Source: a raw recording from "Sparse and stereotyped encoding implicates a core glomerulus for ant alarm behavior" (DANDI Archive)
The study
The authors image odour-evoked calcium responses in the antennal lobe, the first smell centre of the brain, in living clonal raider ants (Ooceraea biroi). They ask how alarm pheromones are represented across its glomeruli and how alike this is between individuals. Other recordings use other alarm pheromones, general odorants or paraffin oil (negative control).

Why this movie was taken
It is one recording of many, from the unilateral alarm pheromone set, and was not chosen for what it shows. A worker 91-98 days into adulthood (ObirOrco-QF2, 15xQUAS-GCaMP6s, ie1-DsRed) received the alarm pheromone 4-methyl-3-heptanone (3%) from 2.3 to 7.3 s. GCaMP6s in olfactory sensory neuron axons brightens as calcium rises. Two-photon, right antennal lobe; up is lateral, right is anterior, but the picture may be rotated or mirrored. Left panel: fluorescence, dim planes brightened. Right panel: largest dF/F among the planes against the first two volumes, black 0% or less to white +150%; falls are not shown, and movement or depth drift can cause speckle, patches or bright edges. Maximum projection of 8 of 33 planes (35-140 µm deep), so depth is lost; sideways shifts corrected per plane, bleaching not. 40 volumes, about 1.2 s apart, 0 to 47.18 s; 0.385 µm per pixel.

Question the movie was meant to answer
Does calcium change in the antennal lobe around the odour, and if so where, when and for how long?

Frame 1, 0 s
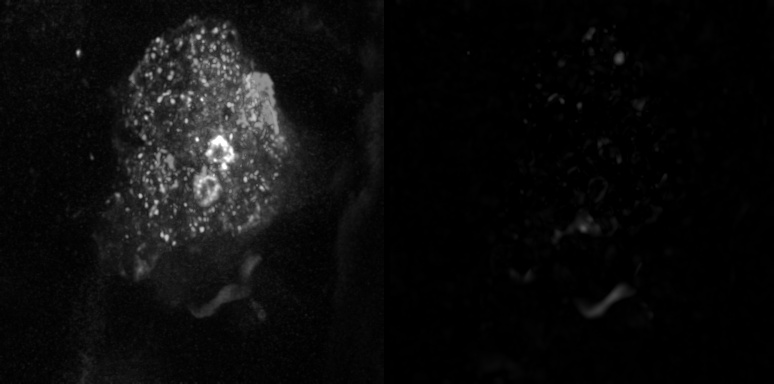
The antennal lobe is at rest, about 2.3 s before the odour arrives. Olfactory sensory neurons in the antenna send axons here, and in insects generally, axons sharing a receptor converge on the same glomerulus, of which this ant has about 500. An odorant opens receptor-Orco channels, the neurons fire, and calcium enters their terminals, releasing transmitter onto projection neurons and local interneurons. GCaMP6s is driven in Orco-expressing neurons, so it reports this sensory input rather than the lobe's output. The test is whether 4-methyl-3-heptanone, an alarm signal that nestmates release, recruits many glomeruli or a few.

Resting GCaMP6s already outlines the lobe as a dense, punctate neuropil, probably axon terminals and varicosities, perhaps with some reporter aggregates. Two strong rings about 10 µm across may be glomeruli with sensory terminals concentrated in their outer rind. A smoother patch at the lobe's edge could be a tightly packed axon bundle or glomerulus. This brightness reflects reporter level as well as resting calcium, so it does not identify active cells. The change map is nearly empty, as it must be for a baseline volume; its faint patches, including one below the rings, probably reflect slight motion, noise or small spontaneous fluctuations.

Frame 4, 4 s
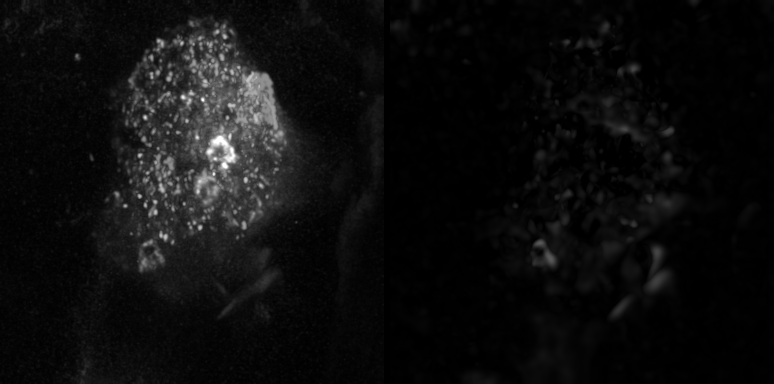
About a second into the odour, the sensory terminals show no clear, strong calcium response. The best candidate is a faint, diffuse band between the brighter ring-shaped glomerulus and the smooth patch at the lobe's edge. It was weakly present around odour onset and is slightly stronger now. Calcium entering a small group of terminals could produce this, but the rise is too weak to separate from drift yet. Odour delivery, receptor activation and GCaMP6s's own rise time could each delay a visible signal.

The small hollow structure at the lobe's lower margin is not an odour response: it was equally distinct about 1 s into the recording, before the odour, and it fades and returns in alternate volumes. The strands outside the lobe switch shape in the same rhythm, so successive volumes probably sample slightly different depths. This also makes spontaneous activity a less likely source of the faint baseline patches. The resting pattern of puncta and rings is otherwise largely unchanged, arguing against lobe-wide sensory activation so far.

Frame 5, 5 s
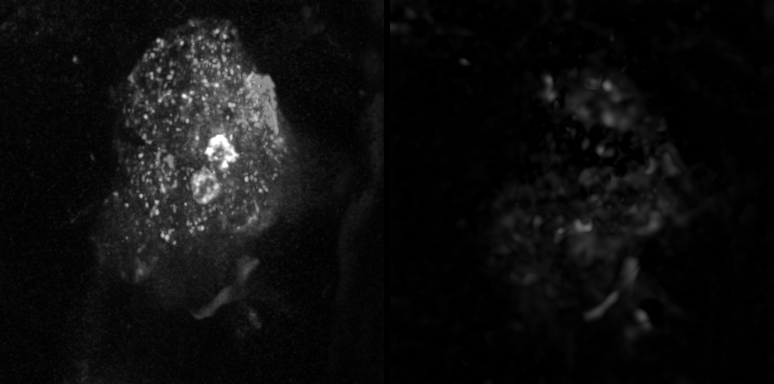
About 2.5 s into the odour, the sensory terminals still show no strong, discrete glomerular response. Weak rises are now more widespread, but most have a doubtful origin. The broadest is a diffuse, lumpy patch in the part of the lobe beside the smooth edge patch, beyond the brighter ring. It partly overlaps the band I flagged at 4 s, which has lost its shape, so that band is now weaker evidence for one activated glomerulus. Modest calcium entry into a group of terminals could explain the patch, but so could neuropil moving in from a neighbouring depth.

Depth sampling has clearly shifted again: the small hollow structure has faded, the strands outside the lobe have changed form, and the dimmer ring is sharper with little matching rise in dF/F. The haze near the rings and lower margin is therefore probably mostly depth change. A small paired spot near the margin opposite the edge patch has come up in this same shifted volume, reaching about +45%, so it is suspect too. A real response should persist across both alternating views.

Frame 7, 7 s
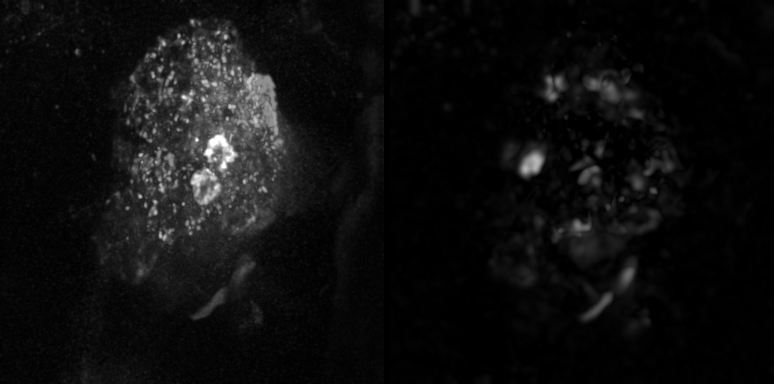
The sensory neurons now show their first convincing response: calcium has risen in one compact, glomerulus-sized cluster of terminals near the lobe margin opposite the smooth edge patch. It was absent 2.5 s into the odour, appeared abruptly about 3.7 s in, and is stronger now, near odour offset, at roughly +100%. Its confined, filled shape, about 9 µm across, and growth over two successive volumes fit axons sharing a receptor being driven together. Drift is a poorer explanation, because the surrounding puncta and the rings keep their layout without a comparable rise. Slow odour delivery or GCaMP6s buildup could account for the delay.

A smaller paired spot farther along the same side has also strengthened. It began one volume before the cluster, as the tissue changed depth, so it is only a possible second site. The diffuse patch I flagged at 5 s has broken into lumps, weakening its case as one response. The brightly labelled rings show only fragmentary changes, so strong resting fluorescence does not predict responsiveness. So far the alarm signal appears to recruit few glomeruli in these planes.

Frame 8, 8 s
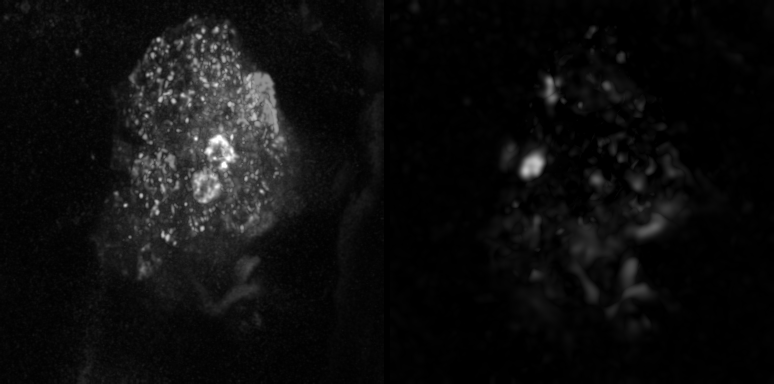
Calcium in the compact glomerulus-sized cluster has stayed high about a second after the odour ended, with a similar shape and a dF/F still around +100% or slightly more. It now persists across volumes in which the surrounding tissue looks different, passing the test I set at 5 s and strengthening the case for a real sensory response. Odour lingering at the antenna or continued firing could sustain it, but GCaMP6s also decays slowly enough to outlast the calcium rise itself, so this does not show that the neurons are still firing.

The diffuse lumps toward the smooth edge patch have mostly faded and the fragments around the rings have rearranged, so my earlier candidates there were probably depth change. The paired spot survives but has narrowed to a streak, leaving it uncertain. A faint oval just outside the main cluster also persists, possibly a weakly activated neighbour. The curved band along the lower margin resembles shifting tissue rather than a new glomerulus.

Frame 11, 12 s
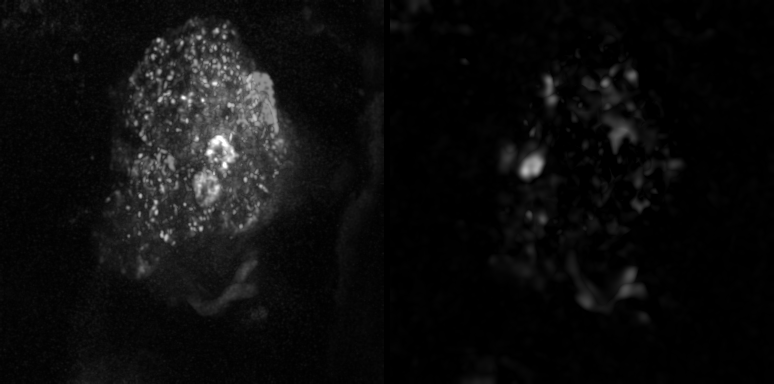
Calcium remains high in the responding terminals nearly 5 s after the odour ended. The compact cluster keeps its outline and is only slightly dimmer, still near +100% at its brightest. GCaMP6s usually decays over about a second or a few, so with so little decline the sensor's lag alone is becoming a weaker explanation. Odour lingering around the antenna, prolonged receptor activation or slow calcium clearance from the terminals could each sustain the signal; these frames cannot separate them.

The faint oval outside the cluster, centred about 10 µm from it, has grown since 7 s and brightens in the resting view as well, so it is now credible as a weaker active site, perhaps a neighbouring glomerulus. The paired spot farther along the same side also persists even as the surrounding speckle rearranges, but it began with a depth shift, so it remains only a candidate. By contrast, the curved band at the lower margin vanished within one volume, supporting tissue shift. An irregular patch between the brighter ring and smooth edge patch has emerged in the last two volumes; its late start and ragged shape favour drift.

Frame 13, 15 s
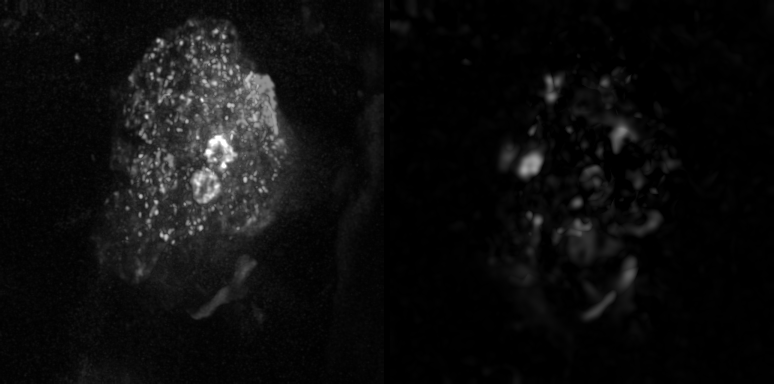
Calcium in the main glomerulus-sized cluster is still clearly raised more than 7 s after the odour ended. It has dimmed only slightly since 12 s, if at all, and has neither shifted nor spread into the surrounding tissue. So slow a decline makes GCaMP6s lag alone still less likely and points to prolonged input, such as odour lingering at the antenna or receptors staying active, or to slow calcium clearance. The neighbouring oval and the paired spot farther along the same side also persist, so this side of the lobe still holds the only consistent activity.

The arcs at the dimmer ring and the rounded haze below it are probably not late sensory recruitment: they strengthen as that ring sharpens and the strands outside the lobe change form, which fits a depth shift. The irregular patch near the brighter ring dipped and then recovered, so it remains doubtful. The curved lower-margin band has returned, so it recurs rather than having vanished for good, as I implied at 12 s.

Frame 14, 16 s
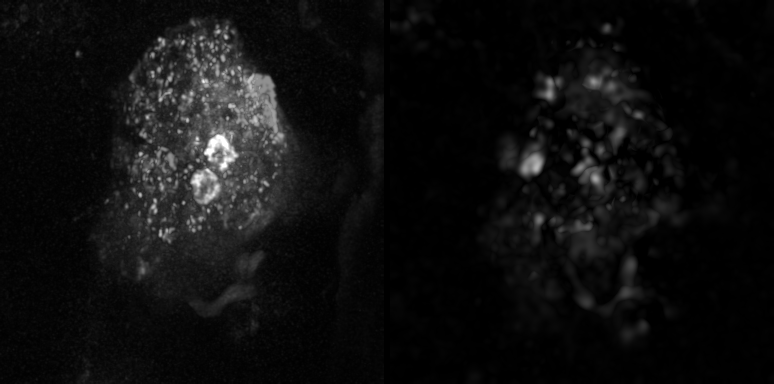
The broad scatter of new signal is more likely tissue movement than a second wave of sensory input. About 9 s after the odour ended, fragments appear within one volume around the brighter ring, with haze toward the lobe's upper part and along its lower edge. The strands outside the lobe, which carry no obvious glomerular pattern, change form at the same moment. Near-simultaneous late firing cannot be excluded, but it should fill whole glomeruli and persist.

The main cluster's terminals still hold high calcium at the same site, though the signal is now strongest in its lower part, with a faint extension above. This reshaping probably reflects the same depth change, so it says little about decay. The neighbouring oval looks weaker and the paired spot is ragged but present. The curved lower-margin band has dissolved into haze and the irregular patch near the brighter ring has narrowed and dimmed, further weakening both as responses.

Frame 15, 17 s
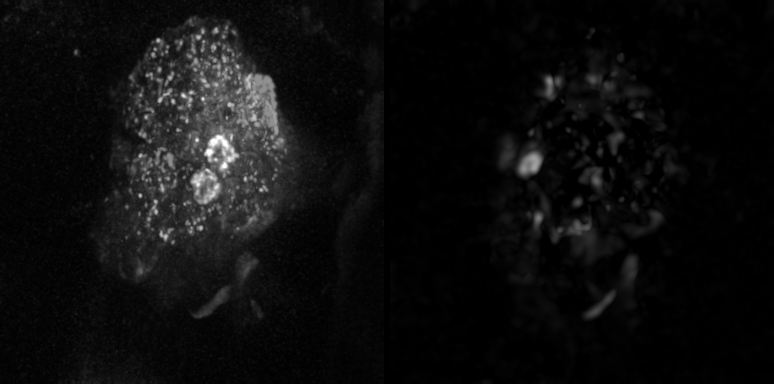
Calcium in the main cluster's terminals remains high about 10 s after the odour ended, while most of the scatter that appeared around it at 16 s has subsided within one volume. Fragments around the brighter ring and haze in the upper lobe have weakened as the strands outside the lobe changed form again, so a brief tissue shift explains them better than a second wave of sensory firing.

The cluster has regained its compact, filled oval shape, supporting my view that its distortion was a depth effect. It is still near +100%, with no clear decay since 15 s. Prolonged input or slow calcium clearance therefore remains likelier than sensor lag alone. The neighbouring oval is still present and the paired spot has narrowed again; both remain probable weaker sites. The curved lower-margin band has returned, as expected of structure moving in and out of the sampled depths.

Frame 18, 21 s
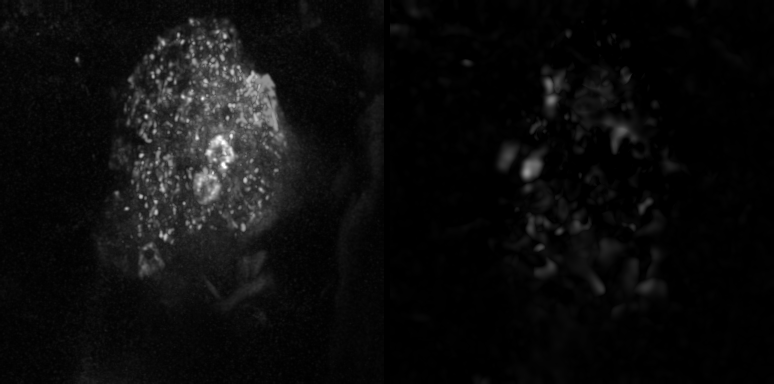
Calcium in the main cluster's terminals is now falling, although it is still clearly raised more than 13 s after the odour ended. Averaged over the cluster, dF/F drops in each volume from about +70% at 17 s to just under +50%, and the area above +50% roughly halves. The fall was already under way at 18 and 19 s, before the tissue changed depth at 21 s, when the small hollow structure at the lobe's lower margin reappeared and the strands outside the lobe broke up. It is therefore probably real decay, with depth adding to the last step. So slow a decline still favours lingering odour, sustained firing or slow calcium clearance over sensor lag alone.

The neighbouring oval has become more distinct. Its persistence through different views supports a second active site, probably an adjacent glomerulus, but its brightening coincides with the depth change and need not mean more calcium. The paired spot also persists, now stretched into two lobes. By contrast, fragments at the rings flared at 18 s and had nearly gone by 21 s, as expected of motion. The irregular patch near the smooth edge patch has strengthened again, but its ragged form keeps it doubtful.

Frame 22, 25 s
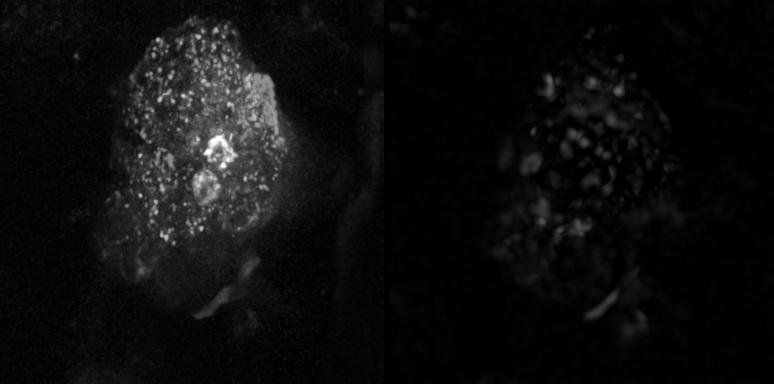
Calcium in the main cluster's terminals keeps falling 14 to 18 s after the odour ended. The cluster dims progressively through successive volumes, including views in which the surrounding tissue barely changes, and ends at roughly half its 21 s level, about a quarter of its peak. The neighbouring oval fades alongside it without moving, which supports both sites sharing the odour response. A slow decline from about 10 s that steepens from about 18 s fits sustained input now waning, perhaps as odour clears from the antenna; slow calcium clearance could contribute.

The cluster's average barely changes between 24 and 25 s, although its brightest part dims as the tissue shifts depth: the small hollow structure fades, the strands outside the lobe change form, and speckle appears around the rings. That speckle is therefore probably not late recruitment. The paired spot has dimmed only a little and still reaches about +50%, so it is not following the cluster closely. The irregular patch near the smooth edge patch disappeared within one volume, favouring drift.

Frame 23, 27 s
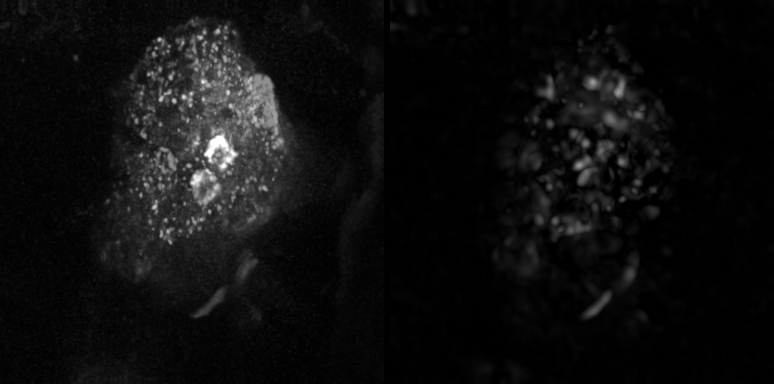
The odour-driven calcium signal in the main cluster's terminals is nearly gone, about 19 to 20 s after the odour ended. Its compact oval has broken into faint arcs averaging about a fifth of its peak dF/F, and the neighbouring oval has faded to haze beside it. This continues the decline under way since about 18 s and fits sensory drive running down, but the loss of outline also suggests that the tissue has moved in depth, so the last step probably exaggerates the fall. The paired spot dims in its upper part but brightens in its lower part, which fits motion better than a shared decay.

Brighter fragments now surround both rings and dot the rest of the lobe, but they are probably not new sensory firing. The rings themselves look fuller and the strands outside the lobe strengthen at the same moment, as expected of tissue shifting through the sampled planes. The fragments are also smaller and more irregular than the responding cluster was. A weak, widespread calcium rise cannot be excluded from these frames alone.

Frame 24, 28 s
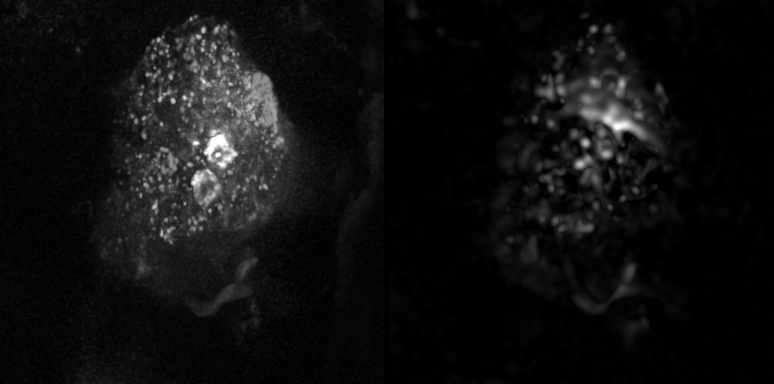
The sensory response in the main cluster is now close to baseline, about 21 s after the odour ended. Its remaining arcs have dimmed slightly further without moving and barely exceed the surrounding speckle, ending the decline under way since about 18 s. The paired spot, by contrast, is back near its strength during the odour response, which weakens its case as a second driven site.

A much stronger signal has appeared within one volume as a curved band crossing the lobe between the brighter ring and the smooth edge patch. It grows from the faint haze and lump present there at 27 s, where the irregular patch came and went earlier. Its long, sharp-edged, tapering form does not resemble a filled glomerulus, and resting fluorescence shows no equally striking new structure. The strands outside the lobe join into one curve at the same moment, so an axon bundle or neuropil boundary shifting in depth is the likeliest cause, with dF/F exaggerated where baseline fluorescence is low. A late calcium burst in axons or adjacent glomeruli remains possible; persistence across the next volumes would support it.

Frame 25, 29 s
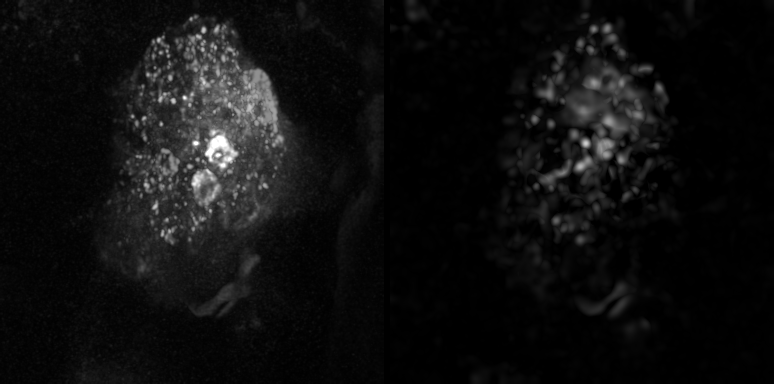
The sensory terminals show no sustained late burst. The curved band between the brighter ring and the smooth edge patch has halved within one volume, about 22 s after the odour ended, and lost its shape, leaving lumps and diffuse haze. It fails the persistence test I set at 28 s. The sensor alone could fade this fast, but the confirmed odour response here took several volumes to halve without breaking up, so a depth shift is the best explanation. The strands outside the lobe split from one curve into separate pieces at the same moment.

The remaining haze coincides with slightly brighter, smoother resting neuropil beside the edge patch. Neuropil from another depth probably causes it, though a weak calcium rise remains possible. Spots around the rings largely hold their places, and the brighter ring looks fuller, suggesting the tissue remains displaced from baseline.

The main cluster has not regained its compact, filled outline. A thin streak on that side of the lobe has strengthened, but its irregular shape fits motion better than renewed glomerular input.

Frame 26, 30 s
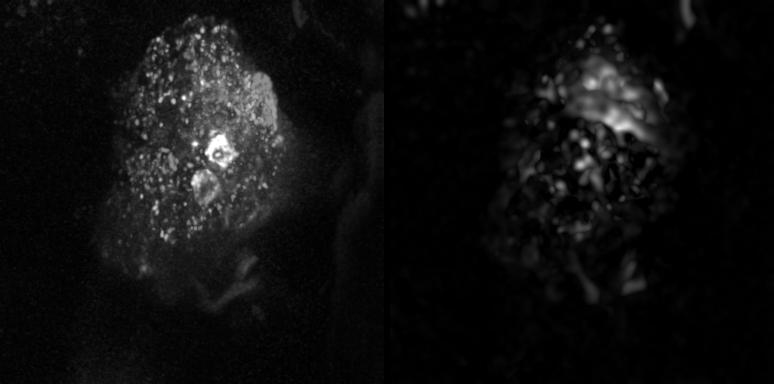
The sensory terminals probably are not firing a second time, although a strong signal has returned between the brighter ring and the smooth edge patch, about 23 s after the odour ended. It sits roughly where the 28 s band did, but is now a broad, lumpy sheet with a sharp edge facing the ring. A signal that is strong, weak, then strong again in successive volumes, unlike the smooth rise and fall of the main cluster, better fits neuropil swinging in and out of the sampled depths. Other tissue moves at the same moment: a strand appears well outside the lobe, and those below its lower margin change form.

The change at 29 s was therefore one phase of a recurring shift, not the end of a brief one. Resting neuropil beside the edge patch is also smoother and brighter, so some added calcium cannot be excluded. The streak near the main cluster has broken up, supporting motion. One irregular piece lies on the lower part of the former cluster at about +45%, but the cluster's filled oval has not returned.

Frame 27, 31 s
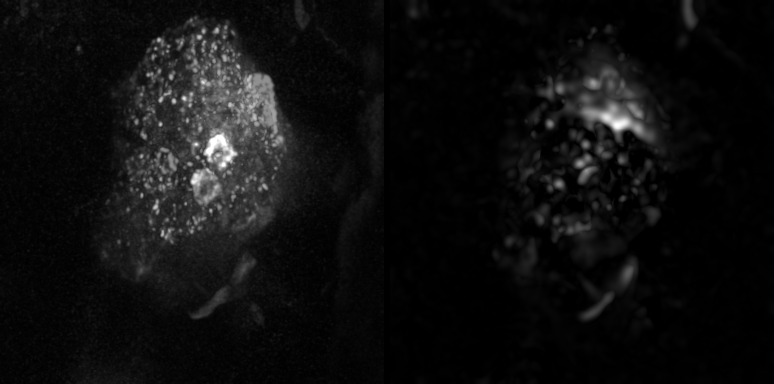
The sensory terminals still show no convincing second response, about 24 s after the odour ended. The sheet between the brighter ring and the smooth edge patch has dimmed over most of its breadth, while its edge facing the ring has strengthened into a narrow, tapering band. This resembles the 28 s band, and the strands below the lobe have again joined into one curve, as they did then. The recurring match favours one tissue position being revisited, with an axon bundle or neuropil boundary entering the sampled depths.

The dimmer ring supports this: it gains a crescent of dF/F along one edge only, as expected of displacement rather than calcium filling a glomerulus. The band has now lasted two volumes, however, so a calcium contribution remains possible. Most spots around the rings hold their places, so the tissue has probably settled away from its baseline depth. The main cluster's odour response has not returned.

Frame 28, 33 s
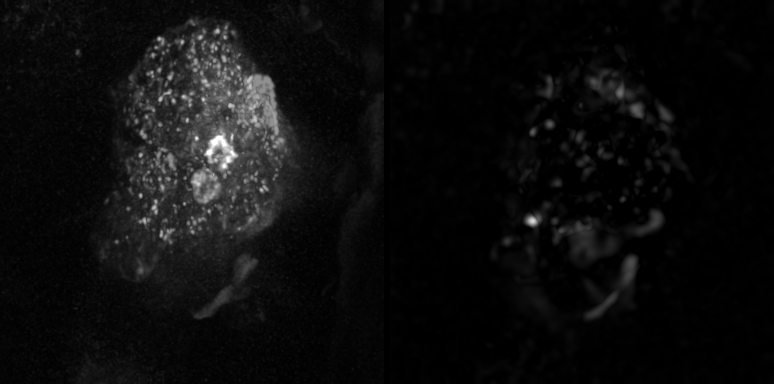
The sensory terminals appear to be returning toward their resting signal about 25 s after the odour ended, with one small exception. The strong band between the brighter ring and the smooth edge patch has collapsed to a few faint lumps within one volume. The fragments around both rings and the crescent on the dimmer ring fade too, suggesting that the tissue has moved back toward its baseline depth, so neuropil leaving the sampled depths remains the best explanation for the band.

The strands below the lobe stay joined in one curve, however, so my 31 s match between their form and the band was too simple. Depth shifts probably differ across the tissue.

One compact bright spot, above +100%, has appeared on the side of the lobe that held the odour response. It is only about 4 µm wide, well under half a ring, so it is too small to be a whole driven glomerulus. The resting view gains bright puncta there while most of their neighbours hold their places and brightness. Puncta moving into the sampled depths or a calcium rise in a few terminals could each produce this; persistence would help to choose.

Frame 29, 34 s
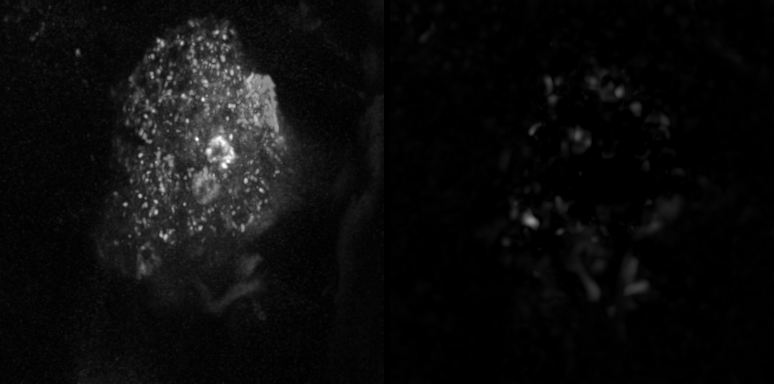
The sensory terminals remain near their resting signal about 27 s after the odour ended, with no clear second glomerular response. The fragments around both rings have nearly vanished, but the dimmer ring is also fainter and less complete in the resting view, so the tissue has changed depth again. Because falls are not displayed, this clearing is not evidence that calcium dropped there.

The compact spot on the side that held the odour response has lasted a second volume, despite the depth change, partly meeting the test I set at 33 s. It is dimmer and more elongated, and still smaller than a ring, so whole-glomerulus input is unlikely. A few displaced puncta and a small local calcium rise both remain possible.

A faint, lumpy patch about the size of a ring has appeared beside the brighter ring, away from the smooth edge patch. Its size would suit a glomerulus, but it arose as the strands below the lobe separated, so motion could explain it unless it persists.

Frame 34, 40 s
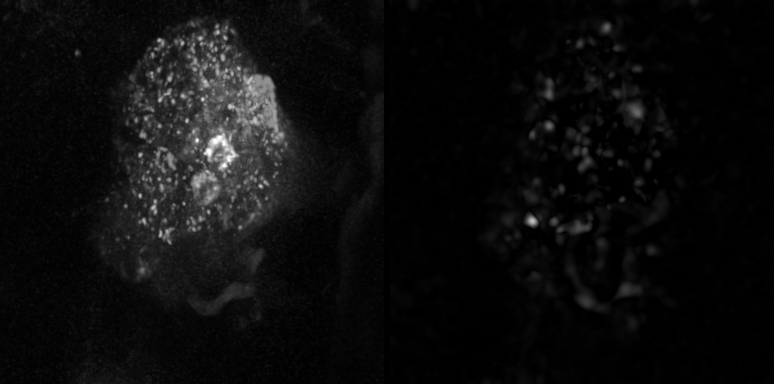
The sensory terminals stay near rest through about 33 s after the odour ended, and no glomerulus is convincingly recruited again. The compact spot on the side that held the odour response has lasted through every volume since 33 s, so it passes my persistence test. It does not spread or steadily decay, and its shape and brightness vary between volumes, as expected if depth still changes how much of it is sampled. Its puncta were absent from that place in earlier views at many depths, and most puncta around it have not changed, so a general tissue shift alone explains it poorly. Locally sustained calcium in a few terminals, or a local rearrangement of bright varicosities, would each fit; it remains too small for a whole glomerulus.

The patch beside the brighter ring has resolved into separate grains that fade and return in nearly the same places, often as the strands below the lobe change form. This fits puncta moving through the sampled depths, not one glomerulus filling with calcium. The lumpy band near the lower margin also recurs, likewise favouring motion. A small diffuse spot near the smooth edge patch has strengthened slightly and remains uncertain.

